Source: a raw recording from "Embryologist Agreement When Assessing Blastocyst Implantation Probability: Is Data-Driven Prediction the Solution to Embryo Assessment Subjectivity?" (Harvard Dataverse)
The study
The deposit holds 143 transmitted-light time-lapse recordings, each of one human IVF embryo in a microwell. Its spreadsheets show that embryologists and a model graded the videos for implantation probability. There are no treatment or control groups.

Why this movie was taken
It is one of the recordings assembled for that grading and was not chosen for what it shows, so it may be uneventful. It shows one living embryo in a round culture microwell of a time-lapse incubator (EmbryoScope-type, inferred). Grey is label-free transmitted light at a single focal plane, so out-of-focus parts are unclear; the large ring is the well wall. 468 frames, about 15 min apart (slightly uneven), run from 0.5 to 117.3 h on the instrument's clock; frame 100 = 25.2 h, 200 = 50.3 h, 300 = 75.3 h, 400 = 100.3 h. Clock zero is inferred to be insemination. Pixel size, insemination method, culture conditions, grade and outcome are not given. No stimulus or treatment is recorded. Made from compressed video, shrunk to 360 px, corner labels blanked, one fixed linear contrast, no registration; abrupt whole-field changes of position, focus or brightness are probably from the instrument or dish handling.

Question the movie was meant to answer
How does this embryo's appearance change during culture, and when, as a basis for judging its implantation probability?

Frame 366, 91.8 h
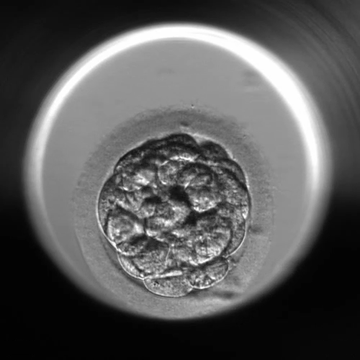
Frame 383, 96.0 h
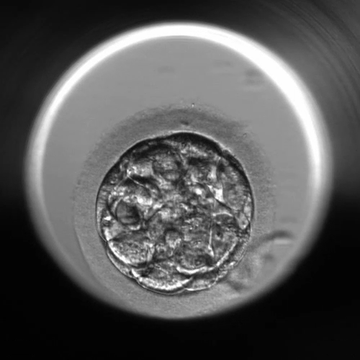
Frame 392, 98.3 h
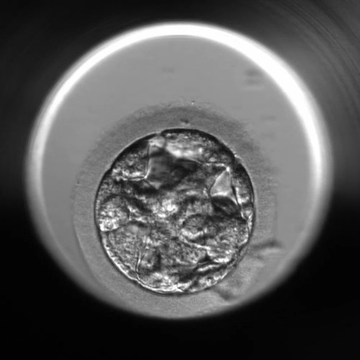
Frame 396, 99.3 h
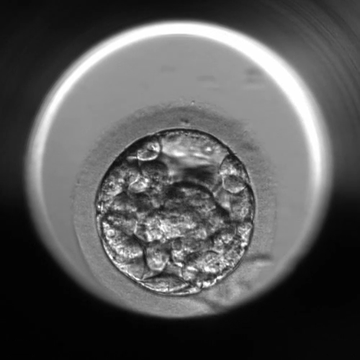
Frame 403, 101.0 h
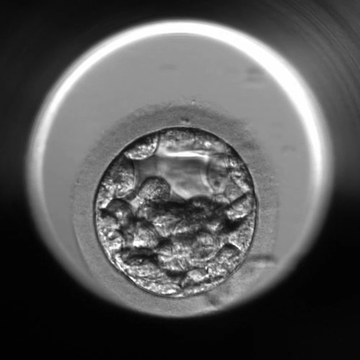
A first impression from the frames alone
The side that loosens in the morula is later the cavity side, and the side that stays compact later bears the inner clump. Seen: at 86.5 to 87.0 h rounded cells stand out mainly along the left and upper margins, while the centre and right remain one mass. The first angular pocket opens on the left flank at 93.3 h, the dominant cavity forms under the upper cells and spreads left, and by 103.5 h the dense clump lies at lower right. Inference: regional weakening of adhesion, probably during mitosis, may leave contacts that fluid opens more easily and so bias the embryonic-abembryonic axis. Fluid is known to open weaker contacts in mouse embryos. One embryo and one focal plane allow only a hypothesis, and cell rearrangement or rotation between 87 and 103 h could make the match accidental.

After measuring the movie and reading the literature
One morula's loose side: no reliable cavity link
In this human embryo, cells on the left stood out shortly before the fluid cavity formed, but an hour earlier cells on the side that later held the inner clump had stood out too and fluid pockets opened on several sides, so the link is not established and may be coincidence.

The tests that would settle this could not be run: blind scoring of all 143 recordings, labelled-cell tracking, and more focal planes. What follows rests on unblinded marks in one embryo and three others.

A human morula makes its cavity by pumping fluid between its cells; the cavity ends on one side and the inner clump on the other. The first reader proposed that the side that loosened at about 87 h foretold the cavity side, while the side that stayed compact received the clump.

At the chosen frames this holds. At frames 345-347 three rounded cells stand out, centred at 163 degrees counter-clockwise from image right, and the later clump sits at 317 degrees, 154 degrees away. A pocket opens at 172 degrees, and the cavity that wins, at about 95 degrees, is in the loosened half. These count for the reader.

As a sequence the story weakens. An hour earlier, at frames 340-342, the two cells most clearly separated in this plane are on the right and lower right, only 44 degrees from the later clump. The clump side therefore did not simply stay compact. The left loosening mostly closes within a few hours. Fluid pockets then appear on several sides: three of five marked pockets lie in the loosened half, two do not, one of them on the future clump side. The left pocket shrinks by frames 384-388.

Angular correlation shows only small in-plane turning in frames 349-392 and recovers imposed rotations. It cannot speak for frames 341-349 or for tumbling. The single focal plane could itself produce a one-sided look, because cells above or below focus are missed; compression and shrinking would not make cells or pockets of this size. Drift is small.

Of two other scorable embryos, one agrees (EQWJ_737, 147 degrees) and one does not (DYUM_571, 90 degrees, first pocket 168 degrees from the loosened side). QJYW_161 agrees for the pocket only and has no distinct clump. Two of three at least 120 degrees apart is expected by chance about a quarter of the time.

My reading is that cells round up at different places and re-adhere, fluid opens many contacts, and one pocket takes over. Division and coarsening are inferred, not tested. Coarsening is described for the mouse embryo in papers I opened (theory); human tracking links division order to clump fate. The record is silent and its paper was not found in open text. The proposed rule is unsupported rather than disproved.

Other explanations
1. Regional weak adhesion biases the pocket and the axis (the reader's reading), or at least the first pocket only. For: 163 versus 172 for the left pocket, winning cavity in the loosened half, clump 154 degrees from the loosened side, EQWJ_737 agrees, QJYW_161 agrees for the pocket by eye. Against: earlier loosening 44 degrees from the clump, pockets on other sides, left pocket shrinks, DYUM_571 disagrees (pocket 168 degrees from the loosened side), and dark upper-central gaps at frames 366-369 may precede the left pocket. Adhesion was not measured. About 0.17.

2. The embryo turned or tumbled inside the zona, so screen sides are not comparable. In-plane turning is small for frames 349-392; frames 341-349 and out-of-plane turning are untestable. About 0.08.

3. Focal-plane effect: other sides loosened equally but above or below focus. Untestable with one plane. About 0.07.

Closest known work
Nearest opened: PMC10656516 (passages). Lipid-vesicle model; summarises mouse work in which fluid opens many small blisters at cell contacts that coarsen, guided by tension gradients, to place the blastocoel. Same: many pockets and one winner. Differs: no human morula, no preceding loosened side. What would be left as new, a loosened side that predicts the cavity side in human embryos, is not established here.

PMC8445475 (passages opened): theory of cavity coarsening in which uneven active pumping biases the final cavity. Differs: pumping rather than loosening, theory only.

PMC8096435 (passages opened): mouse myosin mutants; states that contractility differences guide fluid away from inner-inner contacts. Differs: mouse, no regional decompaction.

PMC7571684 (opened): 143 human oocytes' embryos tracked with refractile bodies; blastomeres dividing early in the 8-to-16-cell round enter the clump more often. Same: human time-lapse, division linked to clump fate. Differs: division order rather than side or axis.

PMC10772106 and PMC13124717 (abstracts only): partial or incomplete compaction scored against outcome, not cavity side. PMC3088645 (abstract only): model of the embryonic-abembryonic axis. The primary mouse paper (Dumortier et al. 2019) was seen only as a citation.

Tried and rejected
Three automatic outlines of the morula, to measure cleft depth by sector, all followed the zona wall or the debris at lower right; their numbers are not used. The texture detector for pockets finds the large upper cavity but misses the visible left pocket at frames 372-381, so its zeros are not evidence of absence; small pockets were marked by eye. Drift is small. Rotation was checked with controls. Not run: blind scoring by a second reader, a test across the 143 recordings (only 3 others offered), membrane tracking, and other focal planes (none exist here).

